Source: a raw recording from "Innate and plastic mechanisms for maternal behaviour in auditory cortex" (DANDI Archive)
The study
The authors image calcium in excitatory or inhibitory neurons of the auditory cortex of female mice while playing pure tones, recorded pup distress calls, or calls morphed to be faster or slower. They ask how much of the cortex's sensitivity to pup calls is innate, and how experience with pups and oxytocin shape it. 'Prototypical' calls have the most common interval between syllables.

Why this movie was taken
It is one of many recordings made across animals, treatments and sound sets, including pup-naive baselines, for comparing responses. This virgin female (C57BL/6) was co-housed with a mother and litter while slowed pup calls were played, and imaged 24 h after she first retrieved pups. Prototypical pup calls were played during the recording; sound times are not stored. One grey panel: in vivo two-photon imaging of a calcium indicator (not named) in excitatory neurons; a cell brightens as calcium rises with firing. About 3.9 frames per s; the clip covers 58.62 s (raw frames 354-587 of 1220). Running mean of 5 frames (1.3 s) and slight smoothing, so fast events are blurred; fixed contrast; no correction for motion or bleaching; fine flicker is photon noise. Scale not recorded. The clip was not chosen for its content and may be uneventful.

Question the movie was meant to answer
Do excitatory neurons in this field change in brightness during the recording, and if so which ones, when, and together or separately?

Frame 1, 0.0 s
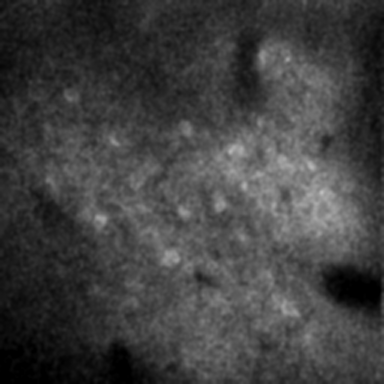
These are excitatory neurons of the auditory cortex, filmed in a living mouse through a calcium indicator. When such a cell fires, voltage-gated channels let calcium into the soma and dendrites, the indicator brightens, and the signal decays as pumps clear the ion. In cortex generally, sound reaches these cells through thalamic and recurrent input while local inhibition, unlabelled here, keeps firing sparse and brief. The recording asks which cells prototypical pup calls recruit in a virgin female who has lived with pups, heard slowed calls and begun retrieving; oxytocin and that experience may have retuned the balance of excitation and inhibition.

At this moment a dozen or so somata stand out modestly from a diffuse glow, which is probably neuropil: the mesh of labelled dendrites and axons, too fine to resolve. Some, such as the cell at the upper left, look like rings, as expected when indicator fills cytoplasm but not the nucleus. The dark oval and elongated gaps are probably blood vessels, which carry no indicator and shadow tissue beneath them. Neuropil is brightest between the vessels on the right, perhaps through denser expression or better optical access. One frame cannot separate active cells from strongly expressing ones, so this serves as the baseline.

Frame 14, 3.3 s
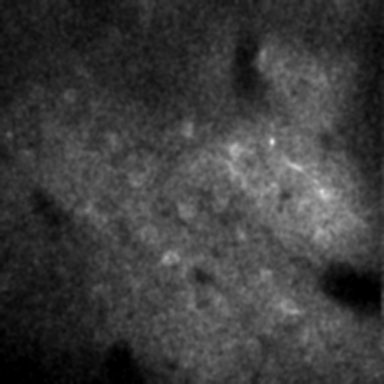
Calcium rises in individual small structures here, not across the population. A compact spot at the far left edge and another right of centre peak at about 1.5 to 1.8 s and have mostly faded by 3.3 s. From about 2.8 s, a thin process among the bright neuropil lights up along its length, together with a small point just above it. The process is probably a dendrite lying in the plane; the points, much smaller than somata, could be dendrites cut across or the edges of cell bodies. Shared timing suggests the process and point may belong to one neuron, filled by back-propagating spikes or a local dendritic spike, but no connection or parent soma is visible.

The soma beside the left-hand vessel loses nearly all of its extra signal between 1.5 and 3.6 s, while the brightest soma below centre and the ring in the central neuropil hold almost steady. So selective a fall fits calcium clearance after earlier firing at least as well as a depth shift, although local movement at the left cannot be excluded. Without sound times, none of this can be tied to a call.

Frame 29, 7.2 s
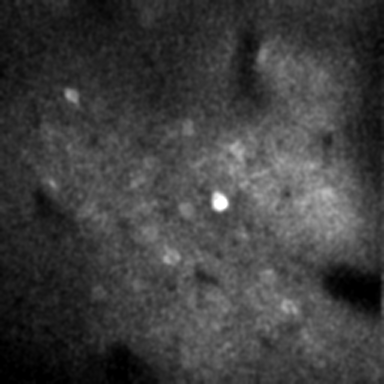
A single neuron near the centre fires strongly, probably in a burst, while its neighbours stay near baseline. Its soma is barely distinguishable at 3.3 s, shows as a ring at 4.1 s, when calcium is rising around a dimmer nucleus, and saturates the display by 4.6 s, so its true peak is hidden. Around 5.1 s fine branches light up from the soma, probably dendrites invaded by back-propagating spikes. They fade by about 6.7 s while the soma stays bright, as expected if thin processes, with more membrane per volume, clear calcium faster; low signal in thin branches could also contribute.

The upper-left neuron brightens later, from about 5.9 s, and is still bright at 7.2 s, as a small spot appears beside the left-hand vessel. Other somata hold steady, arguing against a depth shift. Recruitment is therefore sparse and staggered, and a call may or may not have triggered it. The earlier bright process and point had faded by 4.1 s, supporting a brief calcium event.

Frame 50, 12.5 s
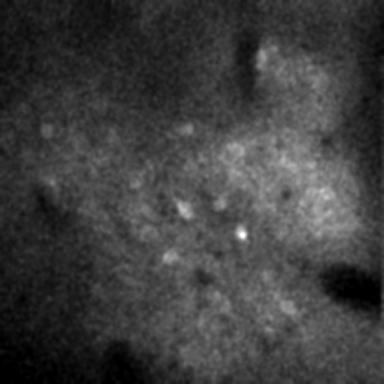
Activity passes to different neurons rather than spreading through the field. The central neuron clears its calcium load over about five seconds: its soma drops below display saturation after 7.2 s, falls more slowly between about 8.4 and 9.7 s, then sinks to a faint profile by 12.5 s. That uneven decline suggests some continued spiking before pumps and exchangers won out, though the clipped peak prevents a proper decay estimate. The upper-left neuron fades sooner, mostly by 8.2 s.

As the central cell dims, a compact structure just below and to its right lights up by 10.8 s, peaks near 11.8 s and is declining at 12.5 s. It lies where the spot flared at about 1.8 s, so this is its second and larger bout. It is smaller than the central soma and tapers on one side, so it may be the edge of a cell body with a dendrite leaving it. The soma left of the central neuron then brightens from about 12 s. Adjacent, sequential activation does not show that one drives the next; separate inputs or spontaneous firing fit equally well. A short neurite in the upper-right neuropil also flares at 8.2 s and fades by 9.7 s.

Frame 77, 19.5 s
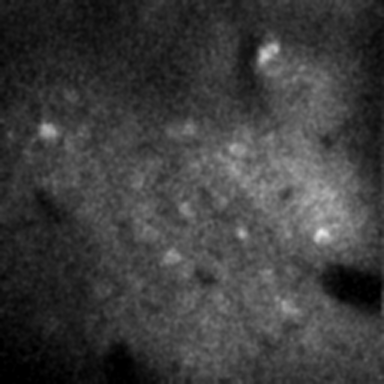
Three widely separated sites now load with calcium, overlapping in time but starting apart. A soma or abutting pair beside the upper vessel brightens by 15.9 s and stays high from 17.2 to 19.5 s. A plateau that long suggests repeated spiking, since one brief burst should already be decaying. A soma above the left-hand vessel rises modestly from 15.9 s and strongly by 19.5 s. One above the large right-hand vessel brightens modestly near 14.8 s, fades by about 16.5 s, then returns at 18.4 s and is bright at 19.5 s. The late overlap could reflect shared input, but the staggered onsets do not require it.

The compact structure below the central neuron dims until about 14.3 s, flares again at 15.9 s, then fades unevenly with a small rise near 18 s. This is its third bout since the clip began, so that cell is firing repeatedly. The soma left of centre has dimmed by 14.8 s.

Vessel outlines alternate between two shapes, so the plane still shifts a little; the upper-left soma, a faint ring clearest at about 14 and 18.4 s, may be moving through focus. The upper vessel cell stays bright in both positions, favouring real activity.

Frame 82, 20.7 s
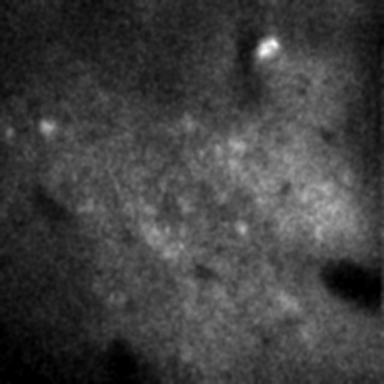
The imaging plane shifts through the tissue here, so most of what changes is which parts of neurons are sampled, not how much they fire. The soma above the large right-hand vessel nearly vanishes by 20.0 s, just as the vessel outlines begin to change and several quiet somata blur. Loss of focus probably explains this better than calcium clearance, and it means that cell's earlier rise may also have been partly movement.

The cell beside the upper vessel stays bright and becomes more compact, while the faint ring below it disappears. Persistence through the shift still favours sustained calcium elevation, though its extra brightness could come from better focus. The soma above the left-hand vessel also remains bright, declining only slightly.

From about 20.2 s a thin process appears left of centre, running toward a patchy bright area by the soma there. It is probably a dendrite entering the plane, with or without calcium entry; steadier frames would be needed to tell.

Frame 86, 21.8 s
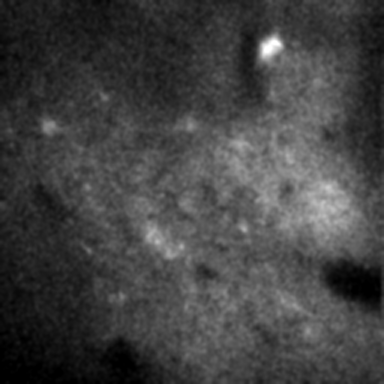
The neuron beside the upper vessel keeps its calcium high, now about six seconds after its rise at 15.9 s, while no new soma clearly joins it. Its signal stays near display saturation, and if anything the bright area grows slightly by 21.8 s. Repeated spiking would explain such a plateau, although abnormally high resting calcium or indicator filling in this one cell cannot be excluded.

The soma above the left-hand vessel dims gradually, consistent with calcium being pumped out after firing. The tissue is still moving through focus, however: the spot at the far left fades alongside it, and dark round profiles sharpen near the centre and in the right-hand neuropil, probably nuclei or unlabelled cells. That soma's decline may therefore be partly optical.

The thin process left of centre fades by 21.8 s as other short neurites appear elsewhere, favouring passage through the plane over a dendritic calcium event. The patch beside it persists with little change.

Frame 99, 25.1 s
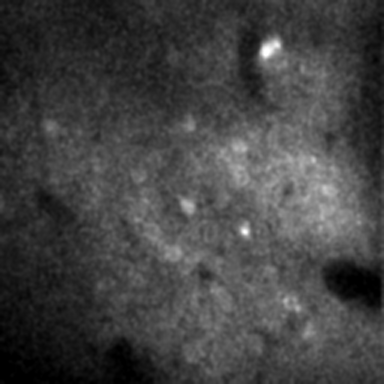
Calcium rises sharply in one compact structure right of centre, barely visible at 24.6 s but bright at 25.1 s. Surrounding neuropil gains nothing comparable, so a spike burst or local dendritic event is more likely than refocusing. It is probably the structure that flared at about 1.8, 11.8 and 15.9 s, which would make this at least a fourth bout. The soma to its left follows a slower course, emerging from about 22.8 s and holding a moderate plateau from 24.1 s; modest firing could explain that, but so could its return to focus.

Several faint somata and a ring toward the lower right sharpen together from about 24 s, while the patch left of centre fades. The plane is therefore probably drifting back, not recruiting an ensemble.

The site beside the upper vessel stays near saturation, over nine seconds after its rise. Its two lobes by 25.1 s fit an abutting pair or one cell around a dimmer nucleus. Such persistence strengthens the case for repeated spiking or abnormally high calcium.

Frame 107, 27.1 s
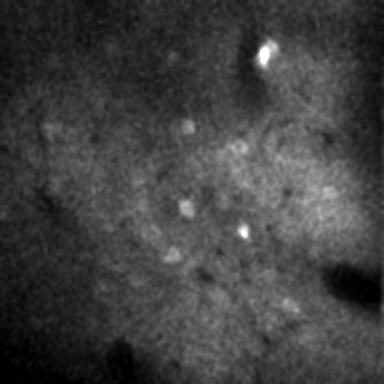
The compact structure right of centre carries its calcium event through to a peak, reaching display saturation around 25.9 to 26.1 s and only beginning to decline by 27.1 s. With 1.3 s averaging, that course fits a short burst of spikes followed by clearance. The soma to its left holds its moderate plateau instead of following it, so the two are not firing in step. The tissue has by now slid most of the way back toward its position before the 20 s shift, when that soma was clearly dimmer; its plateau is therefore more likely sustained firing than focus alone.

At the site beside the upper vessel, brightness redistributes: both lobes ease slightly near 25.9 s, then the lower one saturates by 26.9 s while the upper one stays dimmer. Two abutting neurons, with the lower one firing anew, would explain this, but so would a different slice through one cell. The plane is still moving: a ring-shaped soma in the central neuropil sharpens from about 26.1 s as the lower-right ring blurs. That ring's sharpening is therefore probably refocusing, and no wider recruitment is evident.

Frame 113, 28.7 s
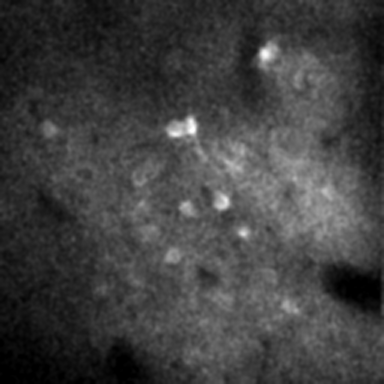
Several neurons load with calcium almost together here, the closest this clip has come to joint recruitment. A soma at the centre, probably the one that fired strongly at 4.6 s, emerges from about 27.6 s and climbs through 28.7 s. Just above the central group, a quiet soma brightens strongly as a second cell body, or another part of the same cell, appears beside it. From 28.2 s a thin process, probably a dendrite, shows running from this pair into the neuropil, as expected if back-propagating spikes carry calcium into it.

Refocusing contributes, since the central-neuropil ring blurs while faint rings appear left of centre and at the upper right. Yet the soma left of centre stays nearly steady, so the much larger gains favour real firing. Shared input, perhaps a call, could explain the near-coincidence, but so could chance.

The compact structure right of centre keeps clearing calcium, supporting a brief burst. The site beside the upper vessel eases too, more in its lower lobe.

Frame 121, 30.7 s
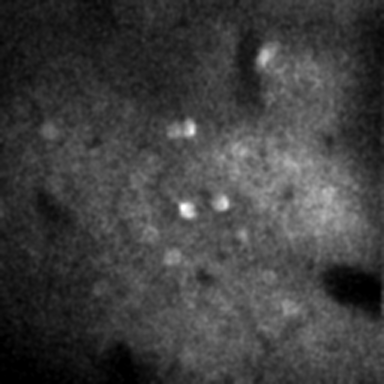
Firing now recruits the soma left of the central neuron as the pair above them starts clearing calcium. That soma is steady until about 29.4 s, then climbs to display saturation in its brightest part by 30.7 s. The central soma beside it eases until about 29.7 s, then regains part of its loss and makes a second, smaller peak at 30.7 s. The two therefore peak together here, although the left soma gains far more. Since the soma below the group stays flat, refocusing alone is unlikely; fresh spiking in the left cell and a little more in the central one fit better. The left cell's large rise still begins about two seconds after the central cell's.

The pair peaks around 29.2 s, then its left member fades somewhat faster than its right, whose peak is partly clipped. Unequal decay mildly favours two abutting neurons over one cell. The thin process appears to join the right member, supporting a dendrite of that cell; it fades to background by about 29.9 s while the soma stays bright, from fast dendritic clearance, focus change or both.

The plane does shift: the upper vessel gap lengthens and faint rings vanish. The dimming beside that vessel may therefore be partly optical. The compact structure right of centre nears baseline, completing its event.

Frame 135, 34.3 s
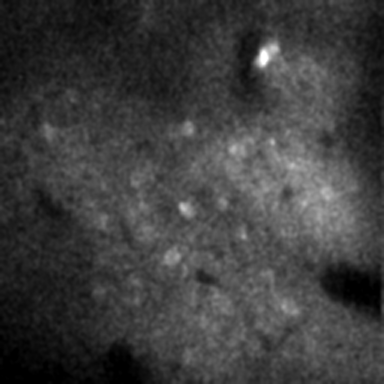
The neurons recruited between about 28 and 30.5 s now clear their calcium, until new activity begins at the very end. The central soma becomes a faint ring by 32.5 s. The soma to its left, which also peaked at 30.7 s, drops at first, holds level from about 31.7 to 33.3 s, then declines but still stands out at 34.3 s; that pause suggests some continued spiking. Of the pair above, the left member is nearly gone by 32.0 s and the right fades over the following two seconds. Falls over several seconds fit short spike bursts followed by pumping and buffering. The soma below the central group stays steady, so general loss of focus or bleaching is unlikely to explain them.

Beside the upper vessel, the lower lobe climbs from 31.2 s and saturates by 32.0 s while the upper lobe stays low. Selective recharging of one lobe suggests renewed firing and favours two separately active cells or compartments. The upper lobe rises only from about 33.8 s and is still climbing at 34.3 s, just as the point in the bright neuropil that flared near 3.1 s lights again. The field is steady and quiet somata gain nothing, so both are probably real calcium entry rather than refocusing.

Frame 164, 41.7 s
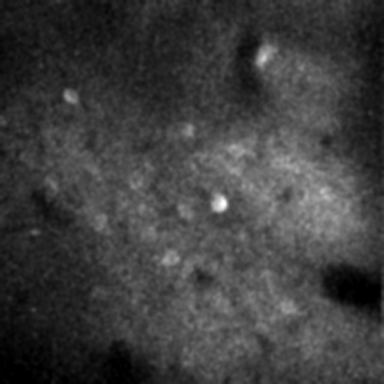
Several sites load with calcium within about a second of each other near 35 s, the second near-coincident recruitment of the clip. Both lobes beside the upper vessel are near or at saturation at about 35.5 s. To their right, the short neurite that flared at 8.2 s brightens again beneath a diffuse glow, peaking near 35.6 s. It probably belongs to another neuron lying just out of the plane, because the vessel site was bright through the 20s without it. The point in the bright neuropil peaks at 35.1 s, and the central neuron begins to rise then. The field is steady, so shared input or chance fits better than refocusing.

The central neuron then goes its own way. A modest bout peaks at 36.0 s and eases, a stronger one saturates by 38.9 s and decays until about 41.0 s, and a third rise is under way at 41.7 s. The soma to its left keeps clearing calcium throughout.

The neurite fades within about two seconds; the lobes decline over roughly five, the upper faster. This reversible fall argues against fixed overfilling with indicator.

The upper-left soma that fired near 7 s appears as a ring at 40.4 s and fills by 41.7 s, probably firing again; because it has moved through focus before, refocusing may contribute.

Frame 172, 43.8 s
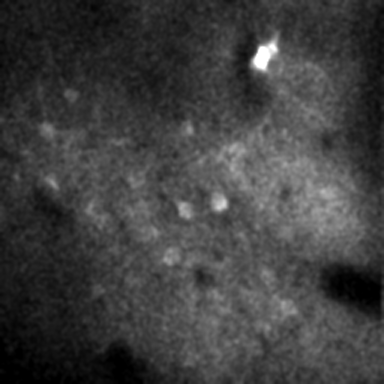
The neuron or abutting pair beside the upper vessel fires again, with calcium spreading beyond the cell bodies. The lower lobe climbs from about 42.5 s and the upper follows, so both are near or at saturation by 43.5 s. A short process then projects from the upper lobe, and a long, thin neurite runs from near the lower one into the neuropil, clearest at 43.5 s and weaker by 43.8 s. Both are probably dendrites invaded by back-propagating spikes, though the long one's attachment is not resolved. This second rise after a decline supports recurrent bursting over fixed overfilling.

The central neuron completes its latest rise, peaking near 42.2 s, and then clears calcium. The soma to its left rises from about 43.0 s, so the two overlap but peak one to two seconds apart.

The upper-left soma peaks at 42.0 s and fades as the spot beside the left-hand vessel flares at 42.5 s and the soma above that vessel returns by 43.8 s. A focus shift probably contributes there, and perhaps to the neurite, but the soma below the central group stays fairly steady.

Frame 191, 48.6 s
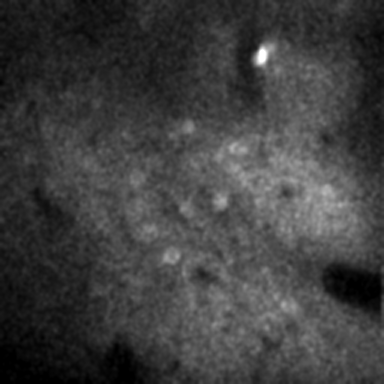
The active neurons now mostly clear calcium together, and no clear new group replaces them. Beside the upper vessel, the upper lobe and its short process fade by 45.3 s, while the lower lobe stays saturated and shrinks to a small bright core by 48.6 s. Unequal loss fits two abutting neurons, or compartments of one cell, clearing at different rates after the burst. The central neuron falls until about 47 s, then makes a small further rise near 48.1 s, perhaps a few spikes, and is fading again at 48.6 s. The soma to its left peaks near 44 s and fades as well, so its rise was brief; the two decline side by side.

The left-hand somata and the spot beside the left-hand vessel weaken and are nearly lost by 48.6 s, probably because the plane shifts there. The soma below the central group holds steady, so focus loss is not uniform and the central declines are probably mainly calcium clearance. A ring in the central neuropil changes shape without a strong gain, favouring refocusing. The compact structure right of centre shows a weak rise around 46 to 47 s, too faint to call a burst.

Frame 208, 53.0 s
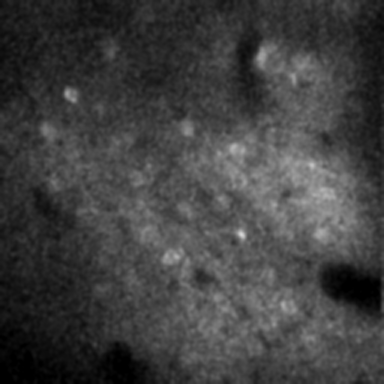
Calcium moves through separate neurons in turn while the long-active site beside the upper vessel clears its load. Its lower lobe falls from saturation to a moderate level by 53.0 s, again favouring reversible activity. To its right, two short neurite-like segments light up from about 49.7 s beneath a diffuse glow and peak near 50.7 s. The left one is the segment that flared at 8.2 and 35.6 s, so the neuron here is in at least its third bout; the right one fades by 51.5 s while the left fades more slowly. They are probably dendrites of an active neuron mostly outside the plane, though edges of one soma around its nucleus are possible. The vessel site is falling as they rise, which supports a separate cell.

The soma above the left-hand vessel returns at 50.2 s, one above the large right-hand vessel peaks near 52.2 s, and the upper-left soma emerges then and is bright at 53.0 s. The compact structure right of centre flares at 53.0 s, probably another burst, as the central neuron fades.

A faint ring near the top left and a second profile beside the steady soma below the central group suggest refocusing contributes. Still, the staggered onsets fit sparse, sequential recruitment better than one shared response.

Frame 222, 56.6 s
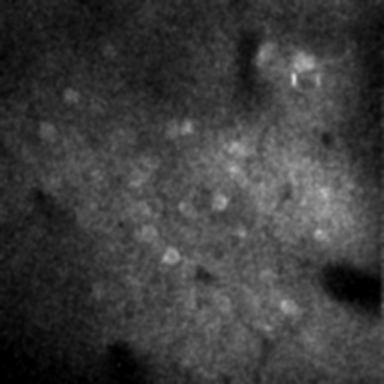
A neuron to the right of the upper vessel site starts another bout of calcium entry, reaching body and processes together. Its left segment has already flared at 8.2, 35.6 and 50.7 s, so this is at least the fourth bout and the strongest. Both segments are almost lost by 54.3 s. They return at 54.8 s, and the left one reaches saturation in its brightest part by 55.5 s as the glow above condenses into a soma-like body, still bright at 56.6 s. A faint process then runs from it away from the vessel. This shared rise strengthens the idea of dendrites filled by back-propagating spikes, and makes edges of a single soma less likely. The segments flank a dark profile, perhaps a capillary or unlabelled cell.

Elsewhere, the compact structure right of centre peaks by 53.5 s and clears, completing a brief burst, while the upper-left soma fades by 54.8 s. The soma above the large right-hand vessel peaks near 54.8 s, then dims. The central neuron returns as a modest ring from 54.3 s, but neighbouring rings sharpen too, so refocusing probably explains much of that.

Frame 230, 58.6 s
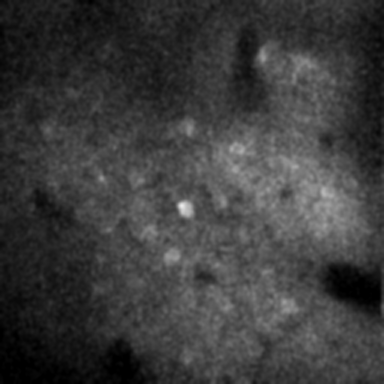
The soma left of the central neuron ends the clip with a new calcium rise, probably from a spike burst. It is a faint ring until about 57.3 s, then fills and is still climbing at 58.6 s, while the central neuron beside it fades. The two are not firing together here.

The neuron right of the upper vessel site loses signal in its body and processes together. The right segment goes by about 57.6 s and the left is faint by 58.6 s, as expected when calcium is cleared after a burst.

The plane also shifts slightly. The steady soma below the central group changes from ring to disc but loses only a few per cent of its brightness; the upper-left soma and those above the left-hand and large right-hand vessels fade, and a ring in the central neuropil sharpens. Some declines are therefore partly optical, but the left soma's large gain against this trend favours real firing. Over the clip, recruitment stays sparse and mostly staggered, with near-coincident groups at about 28.7 and 35 s; without sound times, its link to calls remains open.

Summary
Excitatory neurons of the auditory cortex fire here in a sparse, mostly staggered way. Firing admits calcium, which brightens the indicator until pumps and buffering lower it over several seconds.

The central neuron saturates the display at 4.6 s with its branches visible, then is active again around 28.7-30.7, 36.0, 38.9 and 42.2 s. Its left neighbour peaks near 13, 30.7 and 44 s, holds a plateau from about 24 to 28 s, and is rising again at 58.6 s. A compact structure right of centre flares at about 1.8, 11.8, 15.9, 26 and 53.5 s. Beside the upper vessel, two lobes rise from about 15.5 s: the lower stays elevated with fluctuations until the late 30s, while the upper subsides by 29-33 s and returns at 35 s. Both burst again at 43.5 s and are back near their starting level by the end. A neuron just to their right lights a short neurite at 8.2, 35.6, 50.7 and 55.5 s. Joint recruitment comes closest at 28.7 s, when the central neuron and the pair above it brighten together, and near 35 s, when the upper lobe, its right-hand neighbour, a point in the neuropil and the central neuron rise within about a second. Processes light up with some somata, probably dendrites invaded by back-propagating spikes. Surrounding neuropil changes little; the plane shifts repeatedly, most of all from 20 to 27 s.

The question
Yes: a minority of neurons change, mostly separately, with occasional overlap. The movie answers this partly. The central neuron and its left neighbour give the firmest evidence, because the soma below them stays nearly steady while they rise and fall: compare 28.7, 43.8 and 58.6 s. The upper vessel site is dim at 0 s, bright at 19.5 s, saturated at 43.8 s and dim again at 58.6 s. The pair at 28.7 s also gains far more than refocusing should produce. Changes in the far-left somata and the cell above the large right-hand vessel are less certain because focus shifted. Without sound times, none can be assigned to a pup call.

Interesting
1. The central neuron and its left neighbour can look as if they take turns, but they peak together at 30.7 s and are both bright at 28.7 and 43.8 s. Their brightness is uncorrelated over the clip, within chance, and in another recording of what appears to be the same field they are often active together. Independent inputs are the simplest reading; mutual or shared inhibition is not supported. Confidence is moderate. Correlation over the full motion-corrected recordings, aligned to call times, would test this.

2. The lower lobe beside the upper vessel stays elevated for over 20 s, then bursts again, and the upper lobe does not always follow. Two abutting cells, or two compartments of one, could spike repeatedly; slow clearance or an unhealthy cell are alternatives. A site beside the same vessel also held a plateau of about eight seconds in this mouse's pup-naive baseline recording with pure tones, so long plateaus there do not require pup experience. Sparse prolonged bursting to trained sounds is known in auditory cortex (PMC7459331), but nothing here shows a link to sound. A z-stack and cell-attached recording would separate these.

3. Thin processes lose signal before their somata, near 5-7 s and 29.7 s. Slower somatic than dendritic kinetics are reported in other cortical neurons (PMC6974354), but here the somata saturate the display, which hides their early decline, and depth shifts compete; confidence is low. Faster volumetric imaging at lower gain, with a second, calcium-insensitive marker, would show whether the difference survives.

